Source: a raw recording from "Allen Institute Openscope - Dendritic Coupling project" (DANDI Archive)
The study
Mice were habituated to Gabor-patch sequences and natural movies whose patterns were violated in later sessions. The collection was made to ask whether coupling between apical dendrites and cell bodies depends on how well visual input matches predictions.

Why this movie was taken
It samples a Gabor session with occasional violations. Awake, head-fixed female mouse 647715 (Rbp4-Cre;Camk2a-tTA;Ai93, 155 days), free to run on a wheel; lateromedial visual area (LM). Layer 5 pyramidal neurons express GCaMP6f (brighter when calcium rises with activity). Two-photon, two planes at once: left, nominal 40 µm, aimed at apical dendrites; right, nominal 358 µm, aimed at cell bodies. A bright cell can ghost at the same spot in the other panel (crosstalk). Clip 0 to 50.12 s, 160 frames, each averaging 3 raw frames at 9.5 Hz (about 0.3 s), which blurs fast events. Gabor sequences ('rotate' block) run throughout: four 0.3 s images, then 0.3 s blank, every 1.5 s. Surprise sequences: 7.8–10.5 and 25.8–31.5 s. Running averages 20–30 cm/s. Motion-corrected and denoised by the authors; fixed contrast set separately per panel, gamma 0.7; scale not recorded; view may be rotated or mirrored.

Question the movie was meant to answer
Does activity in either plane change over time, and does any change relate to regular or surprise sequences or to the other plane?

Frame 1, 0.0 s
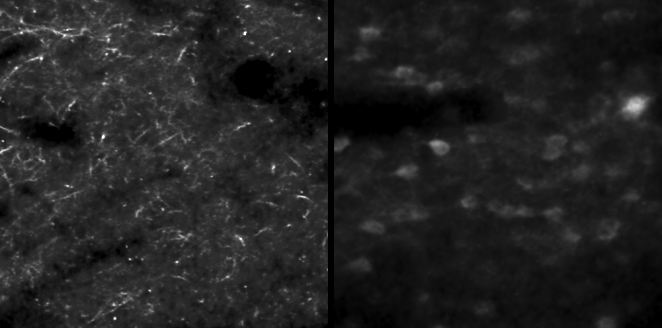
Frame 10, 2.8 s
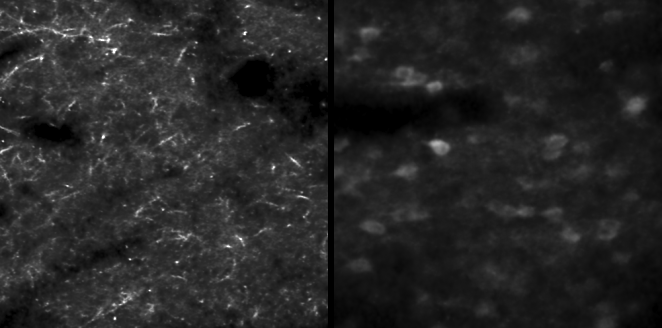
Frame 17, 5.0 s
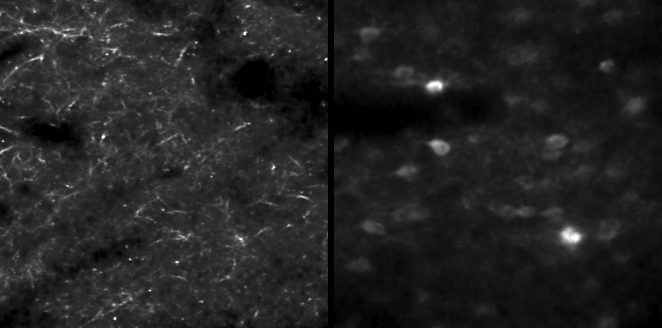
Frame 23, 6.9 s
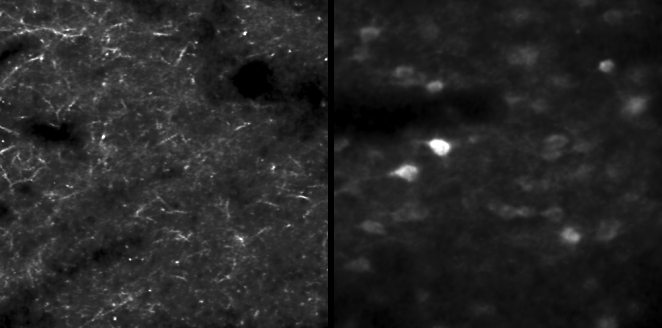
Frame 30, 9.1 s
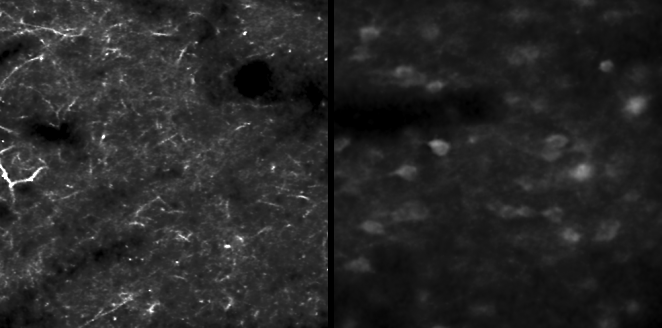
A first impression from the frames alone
The pair's irregular bouts appear locked to one phase of the 1.5 s Gabor cycle. The notes treat these bouts as ongoing turnover with unknown shared drive. Folding the noted flare times on the 1.5 s sequence period tells a different story. Upper-cell bouts at about 0.9, 2.2, 6.9, 10.1, 11.7, 12.9, 14.2, 15.8, 17.7, 22.1, 23.6, 26.2, 30.9, 34.0, 35.3, 37.2, 38.5, 41.3, 48.9 and 50.1 s fall roughly 0.6-1.2 s into the cycle (counted from clip start). Only those near 27.1 and 46.6 s clearly miss. The joint bouts all fall in that window. If the surprise boundaries mark image onset and offset, images run from about 0.3 to 1.5 s of this phase, so the window covers roughly the second and third images plus GCaMP lag. The cells would then be stimulus-driven but skip most cycles, perhaps because each sequence's orientation or the running state gates them. Shared Gabor tuning would explain their co-activity. Caveats: times come from the notes, sampling is 0.3 s, and the folding was done after seeing the data.

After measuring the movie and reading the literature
Two neighbouring neurons fire with the picture rhythm
Two nearby deep-layer visual neurons in one mouse brightened mostly at the same moment of each repeating 1.5-second picture sequence (23 of 25 flares in one cell), so their seemingly irregular flares were timed to the stimulus, although flare size varied from repeat to repeat.

What could not be tested comes first: the stimulus table, each sequence's orientation and a blank period for these cells are not available, so the cause of the locking is inferred. The timing itself was measured.

A pair of layer 5 somata below the long vessel flares at seemingly irregular times. The first reader folded noted times on the 1.5 s Gabor sequence after seeing them. With automatic detection, 23 of 25 rises of the upper cell fall at 0.62-1.04 s of the cycle (interval-shuffle p=0.001), and 12 of 14 of the lower cell at 0.75-1.07 s, where support is weaker (shuffle p=0.04, not significant at high thresholds). A scan that chooses no phase peaks at 1.5 s for both cells. Both halves of the clip and the unsaturated rim of the upper soma agree. Random events passed through the same 3-frame averaging never reached the observed locking (0.61 at most in 2000 runs, against 0.72). Light leak or motion is unlikely, because a bright soma across the vessel is unlocked and other cells lock at other phases.

The locking is not general. In the deep plane 9 of 31 ROIs pass, against 0-6 at decoy periods; in the tuft plane 2 of 56, no excess. Locked ROIs exceed chance in 3 of 4 other Gabor movies, all LM; the AM movie of the same mouse does not reach significance, and the natural-movie control has none.

The plain reading is visual drive. The surprise boundaries put image A at 0.3 s, so the rises come 0.56-0.68 s after A and image B is the likeliest driver; late A or early C remains possible. The claim that the upper cell skips most cycles is wrong: 22 of 33 carry a step above 60 units. The idea that common timing explains the pair's co-activity is incomplete: amplitudes vary together across cycles (rho 0.58), are the highest of 465 pairs and hold at 0.61 after removing the field mean. But the pair was chosen because it looked co-active. Shared orientation preference and shared gain are equally open; sister sequences have a random mean orientation. Running (p=0.08, 0.43) and surprise (p=0.30, 0.42) showed no significant effect, with little power.

No paper on this dataset was found. The nearest opened, PMC10860604, describes sequence-aligned single-ROI traces in layer 5 with the same kind of sequence, and PMC10849505 describes cells selective for one sequence element. What remains is a real but ordinary instance of stimulus-timed firing, plus one pair's shared amplitude, which full-session traces split by orientation would explain.

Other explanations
1. Chance or post hoc folding: unlikely for the upper cell (period set by experiment, shuffle p=0.001, halves agree; about 2%); less firmly excluded for the lower cell alone (shuffle p=0.04, ns at high threshold; about 10%).
2. Three-frame averaging, display scaling or sampling: random events through the same averaging never reached 0.72 (max 0.61 of 2000); unsaturated rim agrees. The authors' denoising cannot be undone here. About 1-2%.
3. Monitor light leak or motion: a bright nearby soma is unlocked, phases differ between cells, shifts <=0.2 px. Weak 1.5 s power in the background (rank 0.05-0.07) is noted; it is compatible with neuropil but also with a small leak. About 2%.
4. Intrinsic ~1.5 s rhythm: the period agrees within about 0.3% and the control movie is empty, but it is a different mouse and no blank period exists for these cells. The only blank (other session) was indecisive: 0.22 deep against window range 0.06-0.53; tuft 0.38 against median 0.33, no difference. About 3%.
5. Running gates amplitude: not shown; rho 0.31, p=0.08 (upper), 0.14, p=0.43 (lower), with coarse 2.5 s running data.
6. Surprise alters response: not shown; upper median 32 in 6 surprise cycles against 154 in 27 regular, p=0.30; lower p=0.42. Underpowered.
7. Shared neuropil inflates pair correlation: ring-subtracted, and 14 of 25 upper events lack a detected lower event; not fully excluded.

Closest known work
Nearest: PMC10860604 (opened in passages): L5 somata and tufts with the same kind of A-B-C-D-G sequence; sequence-aligned traces for single ROIs; orientation decoding from A-D images; authors say receptive fields and tuning could not be measured. Differs: focus on D against U, no phase of individual cells or pair covariation in passages read, different dataset.
PMC10192216 (opened in passages): the sister data descriptor; Gabor positions fixed per image within a session, mean orientation random per sequence.
PMC10849505 (opened in passages): L2/3 V1 cells selective for single elements of ABCD sequences, with 'time fields'. Same principle; other layer, area and stimulus.
PMC5078743 (not opened, abstract): weak clustering of similar orientation preference in mouse V1; a lead for shared tuning only.
Left as new: only this instance in LM layer 5, and the cycle-by-cycle amplitude covariation of one pair.

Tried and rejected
Surprise modulation (6 cycles; p=0.30, 0.42) and running gating (p=0.08, 0.43), a check: nothing significant. Alternation across cycles: upper-cell autocorrelation -0.24 to 0.17 at lags 1-6, a check. Blank against Gabor in rec_15984532: indecisive, a check. Repeat in AM: not significant, a check. Locking in the tuft plane of the main movie: 2 of 56, not above chance, a check. Peak time is a poorer clock than rise time (0.53 against 0.72). Orientation gating: not testable here.

